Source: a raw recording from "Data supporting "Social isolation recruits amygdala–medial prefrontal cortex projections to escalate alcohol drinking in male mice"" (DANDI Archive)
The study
The authors ask how social isolation and the pathway from basolateral amygdala (BLA) to medial prefrontal cortex affect alcohol drinking and neural responses to alcohol and social contact in male mice. Neurons are imaged with head-mounted miniscopes in drinking and resident-intruder tasks.

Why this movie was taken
It is one of many resident-intruder recordings, made before or after isolation, with or without stimulation on counterbalanced days. Male C57BL/6J mouse M2-1, isolated for 14 days, moves freely in its home cage with an unfamiliar juvenile, added roughly 70 s before the clip and present throughout. The clip lies within the 5-minute period of 20 Hz red light (590-650 nm) stimulating Chrimson-expressing BLA axon terminals. Prelimbic cortex is imaged by one-photon miniscope through a 0.5 mm GRIN lens; GCaMP7f brightens when a neuron is active. Left: background-filtered fluorescence. Right: rise above each pixel's 25th percentile in the clip (a difference, not dF/F). 200 frames cover 0-59.7 s, about 0.3 s each, three raw frames averaged. No motion or bleaching correction was added, so shifts can mimic signal. Social contact times, light pulses and scale are not recorded.

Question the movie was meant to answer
How does prefrontal activity behave over time and across the field during juvenile exposure with BLA terminal stimulation after isolation?

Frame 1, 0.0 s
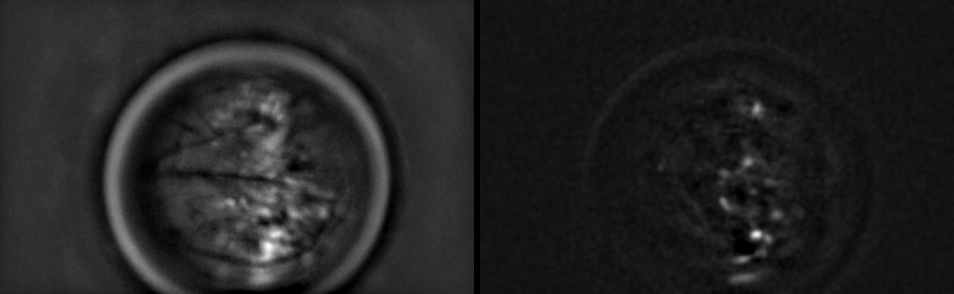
Prelimbic neurons are being watched through a lens in a mouse isolated for two weeks and now sharing its cage with a juvenile. Pyramidal cells here, if GCaMP7f is mainly in them, combine social, arousal and valence inputs. When a cell fires, calcium enters through voltage-gated channels and GCaMP7f brightens within a fraction of a second, then fades more slowly, so each spot reports recent spiking. BLA axons release glutamate onto pyramidal cells and also onto interneurons, and in other work their drive can produce strong feedforward inhibition. The 20 Hz light could therefore recruit some cells and silence others, on top of whatever the juvenile evokes.

At the start activity is sparse: about ten compact, probably somatic sources stand above their own low levels, the strongest near the lower lens edge and another isolated near the top, while most of the tissue stays near baseline. The active cells lie in a band through the middle and lower field, where the fluorescence is also richest; dark vessels cross the tissue and hide cells beneath them. The lens rim shows faintly in the rise signal and a bright-dark pair sits at the lower edge, so slight movement probably contributes there. With stimulation already on, this is not an unstimulated baseline.

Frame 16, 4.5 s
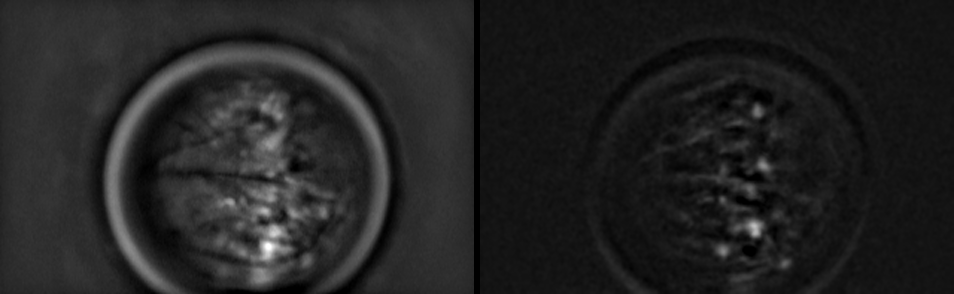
Different prelimbic neurons take turns being active, rather than the whole population rising together. By 1.5 s two sources near the lower lens edge, one on each side of the dark patch, have brightened from near baseline, and they stay visible to 4.5 s. By 2.4 s a mid-field cell also brightens beside an already active one, and it becomes the stronger of the two by 3.0 s as its neighbour fades. The brightest lower source dims over the first seconds, consistent with calcium clearing after earlier spiking.

Onsets scattered over seconds in separate cells argue against a uniform response to each light pulse. Local recurrent input, feedforward inhibition and the mouse's changing behaviour probably all shape which cells fire.

At 4.5 s paired bright-dark streaks along vessels and at the rim indicate movement, so the apparent enlargement of the lower source is not secure evidence of firing. The fainter vessel line from 2.4 s could be movement or a change in vessel calibre.

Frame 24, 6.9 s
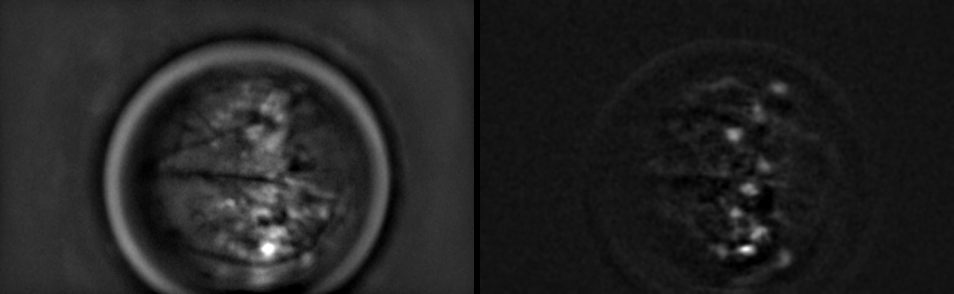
Prelimbic neurons continue to fire in a staggered sequence, and several new cells join within about two seconds. One near the upper lens edge appears by 5.4 s and persists. A lower mid-field cell rises from 5.4 s, peaks around 5.7-6.0 s and then dims, as expected from a short burst followed by calcium clearance. Another in the upper middle emerges at 6.3 s and is still climbing at 6.9 s. Meanwhile the large lower source gradually fades.

The streaks along vessels largely vanish by 5.7 s, so the tissue has probably shifted back. The large lower source outlasts them, which makes real firing there more likely than at 4.5 s. The source just below it replaces a dark patch, so its first appearance may be partly movement, but its further rise to 6.6 s suggests spiking.

Neighbours rise and fall independently under the same stimulation, probably reflecting different mixes of BLA, local and socially driven input; no social cause can be assigned here.

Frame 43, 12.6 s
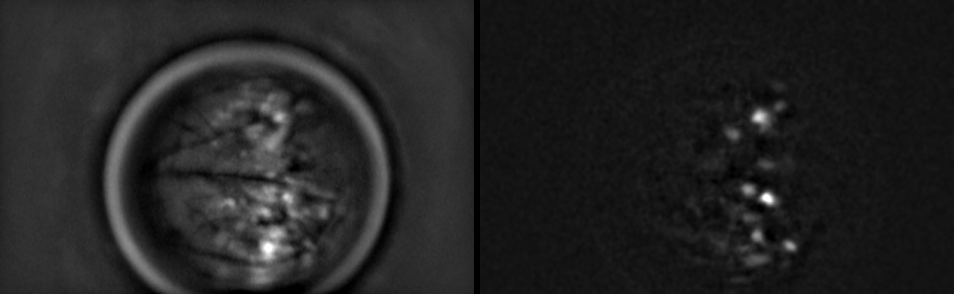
Prelimbic activity passes from one set of neurons to another. The upper-middle cell peaks around 8.1 s and falls to half in about 3.5 s, while the strong lower source loses more than half its rise by 11.7 s. GCaMP7f decays much faster than this elsewhere, though it slows as spikes accumulate (PMC12045362). These tails could therefore be firing that tapers off or unusually slow calcium clearance, and the steep rises are the safer sign of when a cell fires.

New cells then take over. A cell near the upper right rises from about 9.3 s. Beside the persistent mid-field cell, a site that had been dark through 9.6 s begins to brighten at about 10.5 s and is the strongest source by 12.6 s; its neighbour brightens again at 11.7 s but dims as this one climbs. An upper cell and one near the lower right edge also rise sharply by 12.6 s. The rim and vessel streaks are weak then, favouring spiking over movement.

The earlier darkness could be inhibition, but background filtering around a bright neighbour could also produce it. This turnover probably reflects changing recurrent, inhibitory and behavioural input on top of the stimulation.

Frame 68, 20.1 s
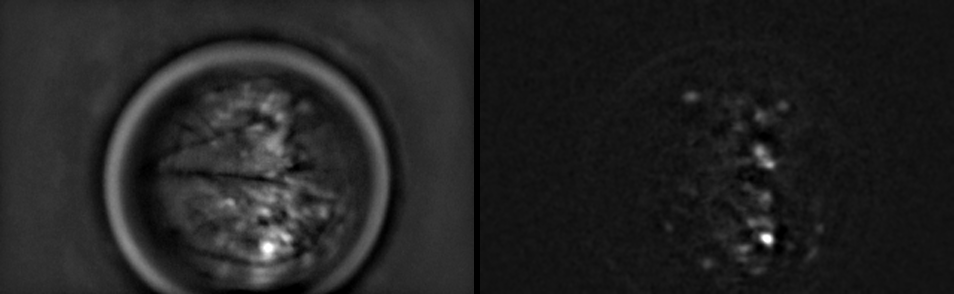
The prelimbic neurons recruited by 12.6 s wind down over about five seconds, and another set then takes over. The mid-field, upper and lower-right cells dim together through 17.7 s, each losing half its rise in roughly 3.5 to 5.5 s, so the fade may be slow calcium clearance after a burst as much as tapering firing. A uniform loss of focus or bleaching would not explain this, because by 16.2 s a cell near the upper edge and a source at the lower edge have brightened.

After this low point, a cell above mid-field climbs by 18.9 s and an adjacent source joins it by 20.1 s. A far upper cell, away from the main active band, also appears by 18.9 s. The strongest newcomer occupies a lower site still dark at 16.2 s, beside a fading source. Tissue movement is evident at the rim at 13.8-15.0 s and again faintly at 18.9 s, but this compact rise continues as the rim weakens, favouring spiking.

The fading cells had risen within about two seconds of each other, so their overlapping decline needs no shared inhibition; some shared input at the start is possible, although behaviour could also have changed. Stimulation has not locked the cells into steady activity.

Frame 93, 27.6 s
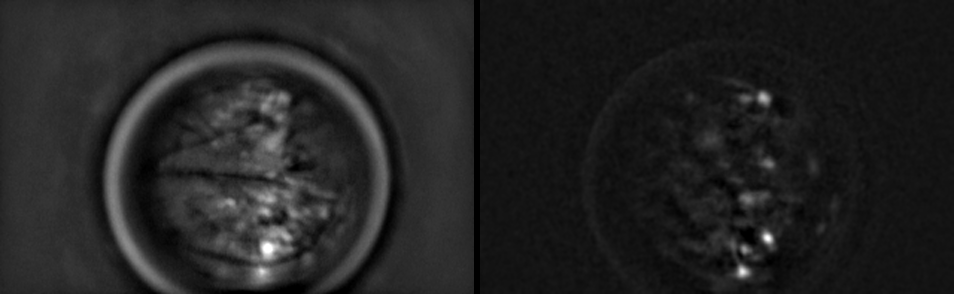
One lower prelimbic neuron dominates after an unusually large burst, while most of its neighbours fade. It climbs to a peak at about 21.3 s and then declines steadily, keeping about 57% of its rise by 27.6 s; it seems constant in the rise signal only because that display reaches its ceiling. The fall is slower than in its neighbours, which could reflect some remaining spikes or slower calcium clearance after heavy firing, but it is not evidence of steady sustained drive.

The pair above mid-field fades through 26.4 s and the far upper cell is almost gone by 25.2 s, as expected after their own earlier bursts, so no added inhibition is needed. New firing is sparse here: a cell near the upper edge rises at about 21.0-22.2 s and again near 26 s.

By 27.6 s activity spreads again: a second cell near the upper edge, a lower-edge source, mid-field sites and one member of the fading pair brighten. The rim and vessel signals at 21.3-25.2 s indicate repeated movement, and the rim remains faintly visible at 27.6 s. The shift is small by then, and the lower-edge source climbs steeply from 26.4 s as a compact spot, so firing there is likelier than displacement.

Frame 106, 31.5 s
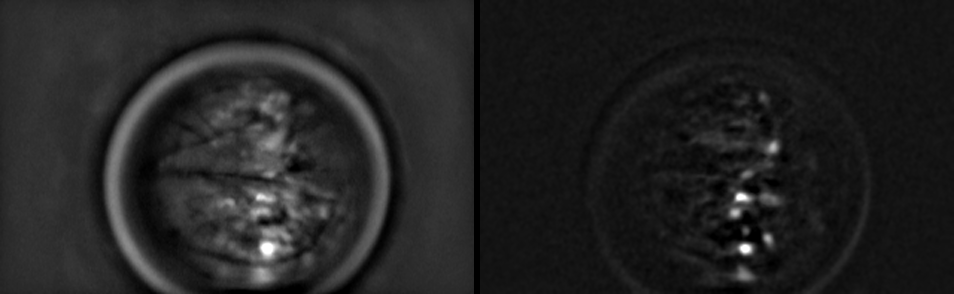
Prelimbic activity concentrates in a narrow column of neurons through the middle and lower field as the balance shifts between close neighbours. The dominant lower cell continues its decline, to about 40% of its peak rise by 31.5 s, while the source beside it brightens from about 27 s and overtakes it near 28.5 s. A mid-field pair also rises by 28.2 s, and its left member is among the strongest sources by 31.5 s. Above them, one cell peaks near 28.2 s and fades as its neighbour emerges from 28.8 s and takes over; the upper-edge cell gradually dims.

Most of these changes begin while the rim is weak, favouring spiking. Each handover is a new burst beside the fading tail of an older one, so cells that receive different input at different times could explain it; local inhibition is possible but is not needed to end each signal.

From 30.3 s, rim and vessel streaks indicate movement. The source below the mid-field pair jumps at 30.0-30.6 s, too steeply and compactly for so small a shift, and then fades smoothly, so it is probably firing. The short streak above the pair at 31.5 s is less secure. Dark gaps between bright cells cannot be read as inhibition, since movement and background filtering can also make them.

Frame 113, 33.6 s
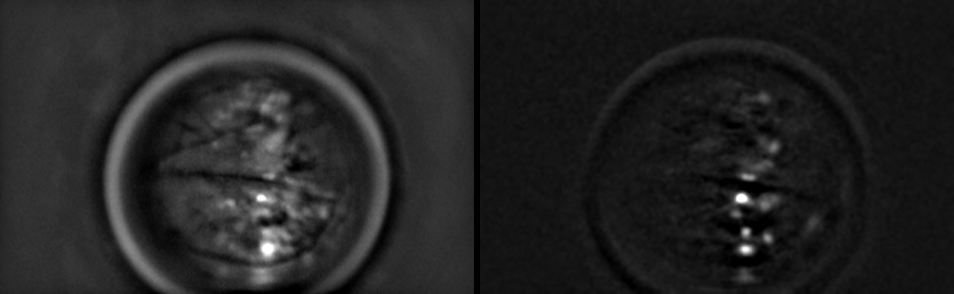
Prelimbic activity becomes more selective: two neurons in the central column, one mid-field and one lower, stand out while weaker cells around them fade. The mid-field neuron keeps climbing until about 33.0 s, more than two seconds into its rise, so it is still spiking on recurrent, BLA or other input. The lower one reaches the ceiling of the display, so its level is high but its apparent steadiness cannot be judged. The cell above mid-field and the source just below the mid-field pair fade gradually, as expected after earlier bursts, and need not be losing input to inhibition.

Two new sources join. Just above the lower neuron, a site that was faint at 31.5 s climbs steadily to about 33.0 s, then levels off. Above the mid-field pair, a short streak sharpens to a peak at about 32.1 s and then dims like the other cells. Both rise while the rim stays weak, favouring firing over movement.

At 33.6 s the rim and a dark vessel line sharpen abruptly, indicating movement or a vessel change. The diffuse patch toward the lower right, building from 32.1 s beside a vessel, is not secure as neuronal activity.

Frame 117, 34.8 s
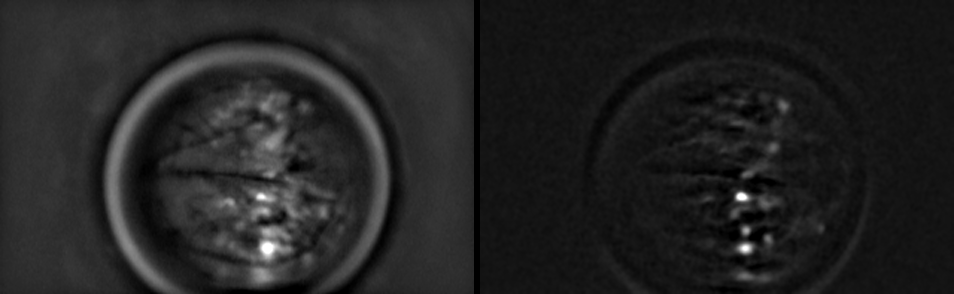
The two brightest prelimbic neurons, one mid-field and one lower, still dominate, but recruitment has slowed and weaker cells around them wane. The mid-field neuron has passed its peak and loses about a tenth of its rise between 33.6 and 34.8 s, so its burst is probably ending. The lower one stays near the ceiling of the display, where a small decline would be hidden. Both remain bright although the tissue shifts one way and then the other, so displacement does not explain them. The cell above mid-field dims only slightly.

Near the upper lens edge, one cell fades from about 34.2 s, and a compact source beside it appears then and strengthens by 34.8 s. Rim and vessel streaks return at the same time, but the new source rises far more than such a small shift would produce there, so it is probably a new cell firing.

The vessel line and rim both weaken by 33.9 s, favouring movement over vessel constriction at 33.6 s. The diffuse lower-right patch outlasts that weakening and fades by 34.5 s, so movement alone is unlikely to explain it; out-of-focus neuronal activity is possible. By 34.8 s the rim contrast has reversed, making the lower-edge streak insecure as firing.

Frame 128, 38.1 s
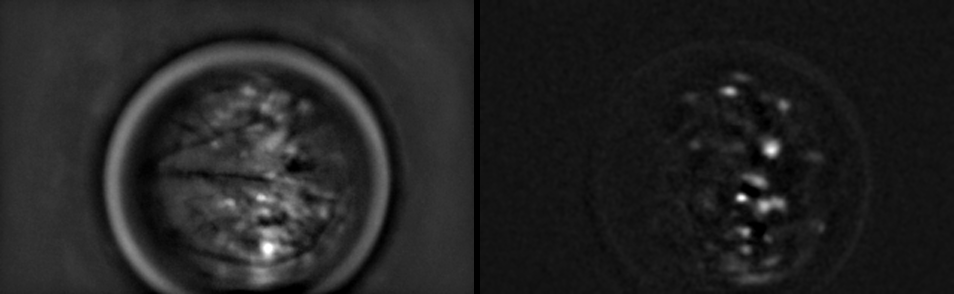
Prelimbic activity widens again from two dominant neurons to a larger group, with recruitment spread over about three seconds. Two adjoining sources beside the mid-field neuron brighten first, from 35.4 s, peak at about 36.0 and 36.6 s and then ease. The cell above mid-field, faint at 34.8 s, climbs from about 35.7 s to become one of the strongest sources by 38.1 s, a rise long enough to imply more than two seconds of continued firing. Near the upper edge, another cell starts at about 36.6 s and climbs to 38.1 s. Most of these rises occur while the rim offset stays nearly constant, which favours spiking over movement. Recurrent, BLA or behaviour-related excitation could drive them; nothing here separates these.

The two earlier leaders meanwhile decline: the lower one loses more than half its signal between 35.1 and 38.1 s, and the mid-field one is down to about two thirds of its peak rise. They look like bursts that have ended, with calcium still clearing.

By 38.1 s the rim and vessel streaks have largely cleared. The source near the upper right edge persists without them, which supports real firing. A source just above the mid-field neuron was emerging by 37.5 s, but its sharper appearance at 38.1 s may partly reflect the tissue shifting back.

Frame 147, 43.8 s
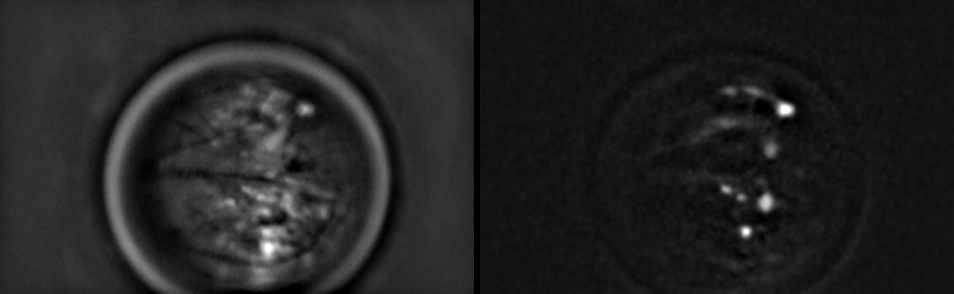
Prelimbic activity narrows again and passes to a different few neurons. A cell near the upper right of the field, faint at 38.1 s, climbs from about 39.3 s, is the strongest source by 42.6 s and is still rising at 43.8 s. A rise lasting more than four seconds means that the cell keeps adding spikes under sustained drive, recurrent or from the BLA, rather than firing one brief burst.

In mid-field, the long-active neuron fades while a source beside it appears by 39.9 s. Of the adjoining pair, one member brightens sharply to 40.8 s and then slowly dims but stays bright as its partner wanes. A lower cell brightens sharply between 40.8 and 42.0 s and stays bright, while the cell above mid-field declines steadily. Fresh bursts beside fading neighbours again point to cell-specific excitation; the fading itself needs no local inhibition.

These changes mostly precede the arcs that build along upper vessels from 42.0 s and are strongest at 43.8 s. The rim offset shrinks while the arcs grow, so simple sideways movement does not explain them; a vessel change, a small focus shift or out-of-focus signal could. The streak beside the fading upper-edge cell is therefore not secure firing.

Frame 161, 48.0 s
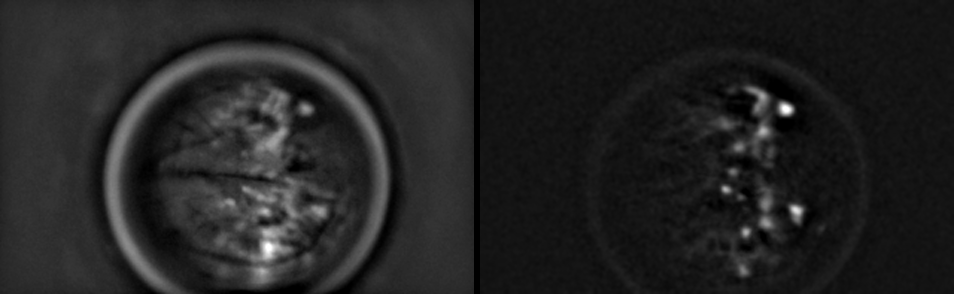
Prelimbic activity spreads to new neurons while the set active at 43.8 s mostly winds down. The upper-right cell peaks at about 45.0 s, ending a rise of nearly six seconds, and then loses about 40% of its signal by 48.0 s while remaining among the brightest; its sustained firing has probably stopped or weakened. The long-lit mid-field and lower cells dim gradually, as expected after their own bursts.

The clearest recruit lies toward the lower right: barely detectable at 45.0 s, it climbs to about 47.4 s and then levels off, so it spiked for roughly two seconds. A central cell above the mid-field pair rises faster, by 45.9 s, then fades, more like a short burst. Another above it emerges by 47.4 s. These staggered onsets again suggest cell-specific input rather than a uniform response to the light.

Beside the upper-right cell, the streak develops a compact bright end that rises within about a second to 45.3 s and then slowly fades, so real firing there is likely. The sudden chain of diffuse sources at 48.0 s coincides with a brighter rim, so movement or a focus change could produce much of that apparent synchrony, although a lower member of the chain was already brightening at 47.7 s.

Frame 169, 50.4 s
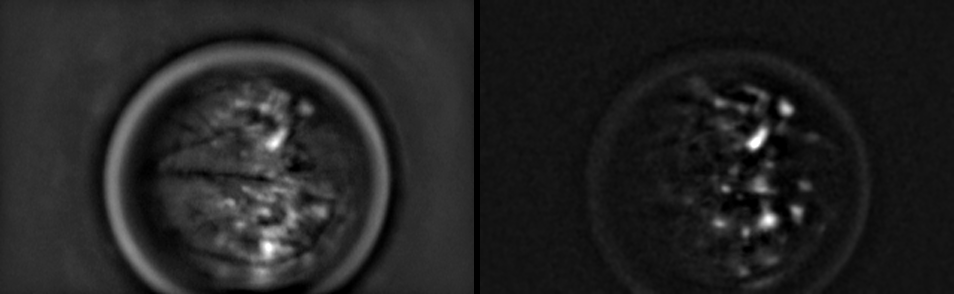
Prelimbic activity shifts from the upper-right neuron to a site just below and to its left. That site lies within the diffuse chain seen at 48.0 s. It sharpens by 48.9 s and climbs steadily to become the strongest source by 50.1-50.4 s, so part of the chain was probably real firing starting up. The rise continues through 49.2-49.5 s, when the rim is weak, and suggests accumulating spikes under sustained recurrent or BLA drive. Its elongated form, brightest at the lower end, could be two adjoining cells or one cell beside a vessel.

Lower in the column, another neuron brightens until about 50.1 s, while the upper-right and lower-right cells dim gradually, as expected after their bursts. Near the upper edge a smaller cell peaks at about 49.2 s. A cell above the lower-right one emerges at 49.2-49.5 s and strengthens. A lower-left source appears by 50.1 s; the rim returns then, but the rise is compact and much larger than so slight a shift should give, so it is probably firing. The thin horizontal streak beside the central vessel probably reflects tissue movement.

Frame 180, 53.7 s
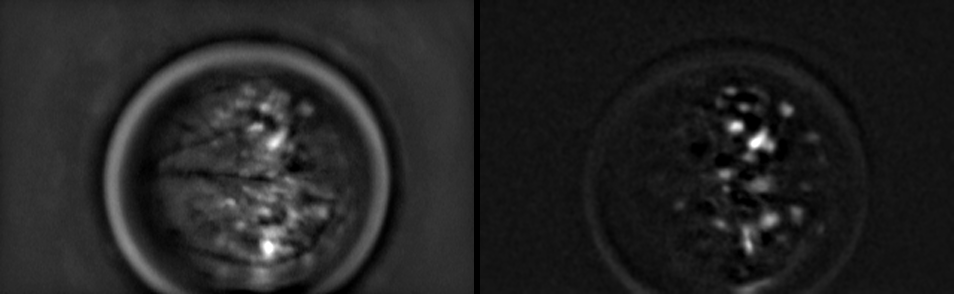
Prelimbic activity gathers around the strongest upper neuron as cells close to it join and several lower ones wane. That neuron loses only about 15% of its signal between 50.7 and 53.7 s, slower than most fades in this tissue, so it is probably still spiking on recurrent, BLA or other drive. Near the upper edge, a cell jumps up between 50.1 and 51.0 s and then dims. A source against the right side of the dominant neuron emerges by 51.6 s and is distinct by 52.2-52.5 s, so a second, adjoining cell has probably started firing. To its left, another cell is faint at 52.2 s and climbs to become one of the brightest by 53.7 s. A third, lower and further left, appears by 53.1 s and persists. These staggered onsets suggest local recruitment rather than one shared pulse response.

The main lower cell and the lower-right cell dim gradually, as expected after their bursts. The lower-left source persists when the rim nearly vanishes at 51.6 s, which supports real firing.

A narrow streak low in the column lengthens from 52.2 s; it could be a process, adjoining cells or a vessel edge. The rim darkens at 53.7 s, so the new dark patches there are not secure inhibition.

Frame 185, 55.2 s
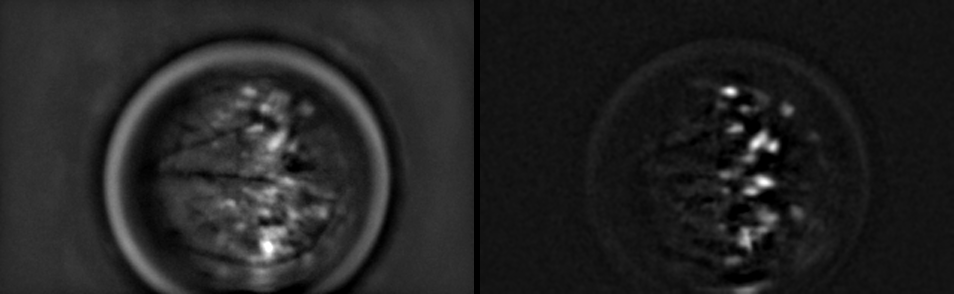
Prelimbic activity moves from the upper cluster back toward mid-field as two adjoining neurons become strongly active. At 53.7 s their site is a dim, diffuse patch; by 54.3 s it resolves into two compact sources, and both brighten to 54.6 s. The right one then becomes stronger while its partner falls by about a third, so two cells with partly shared input, recurrent or from the BLA, are likelier than one cell.

In the upper cluster, the cell left of the dominant neuron fades from about 54.3 s. Its rise and loss within about three seconds suggest a short burst, but it falls to half in about a second, much faster than most cells here, while the tissue is moving back, so displacement probably exaggerates the drop. The neighbour on the dominant neuron's right strengthens as that neuron dims, which supports their being separate cells. A cell near the upper edge also climbs steadily to 55.2 s.

The rim offset is strongest at 54.0-54.6 s, yet the mid-field pair stays bright as it weakens at 54.9 s, favouring firing. Vessel streaks at 55.2 s make the final sharpening and new dark gaps less secure.

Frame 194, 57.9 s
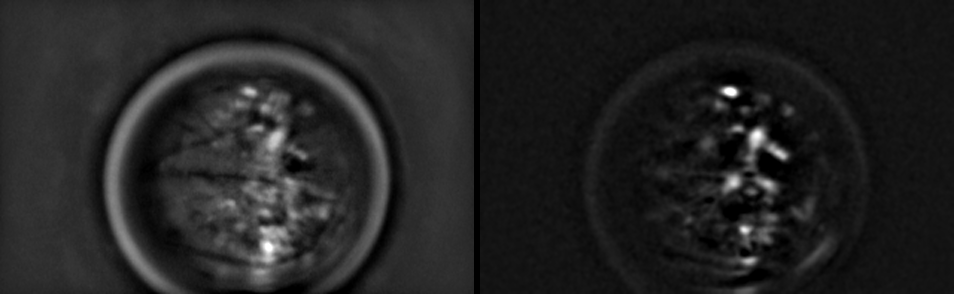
Prelimbic activity turns over in mid-field while the upper neurons stay engaged. The adjoining mid-field pair winds down: its left member is faint by 56.4 s and the right one dims more slowly. To their left, a site that held only faint spots begins to brighten at 56.7 s and is among the strongest by 57.6-57.9 s. This rise follows the sharp movement at 56.4 s and continues as the rim and vessel streaks weaken, so new firing is likely.

The upper-edge cell remains very bright, and the dominant upper neuron, which had dimmed by about half from its earlier peak, strengthens again from about 56.7 s, so both probably fire anew. The dominant neuron's right-hand neighbour lengthens into a bar; its outer part begins rising at 55.8 s, before the sharpest movement, and climbs smoothly through it, so another adjoining cell has probably started firing.

Low in the column, the diffuse streak gives way to a compact source by 57.6 s, possibly a cell within it, and a source near the lower lens edge climbs from about 56.7 s. The growing arc near the lower-right rim suggests lingering tissue deformation or focus change, so the changes of shape are less secure as firing.

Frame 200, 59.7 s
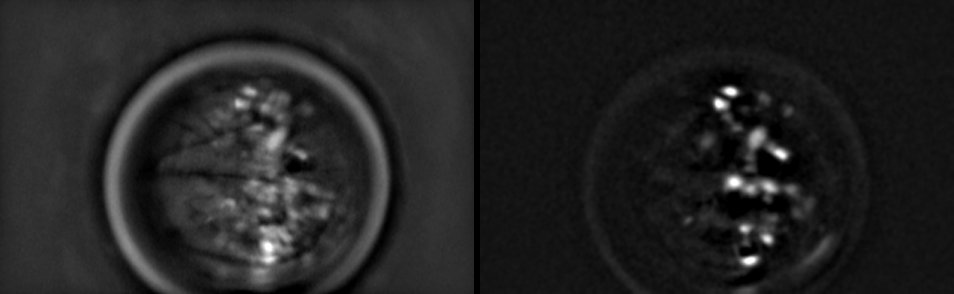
Prelimbic activity broadens again at the end of the clip as neighbours of already active neurons join. Below the bright upper-edge cell, a second cell climbs steadily from 58.2 s and nearly matches it by 59.7 s. The new mid-field cell strengthens until about 59.1 s and then holds. The left member of the earlier pair brightens again, the right one brightens along its outer flank, perhaps an adjoining cell, and a fainter source beyond completes a row by 59.7 s. Low in the column, a cell rises to about 59.1 s beside one that dims, and a source at the lower lens edge becomes one of the brightest. These graded rises as the rim fades favour renewed firing on shared recurrent, BLA or other drive. The row lies beside a vessel, however, so its outermost, latest source is less secure.

The bar's far end becomes compact and bright while the dominant upper neuron dims, supporting a separate active cell there. Across the minute, changing subsets fire under continuing stimulation. A session of the same mouse without light shows similar seconds-long turnover, so stimulation is not needed for it; without contact times, the juvenile cannot be assigned as the cause either.

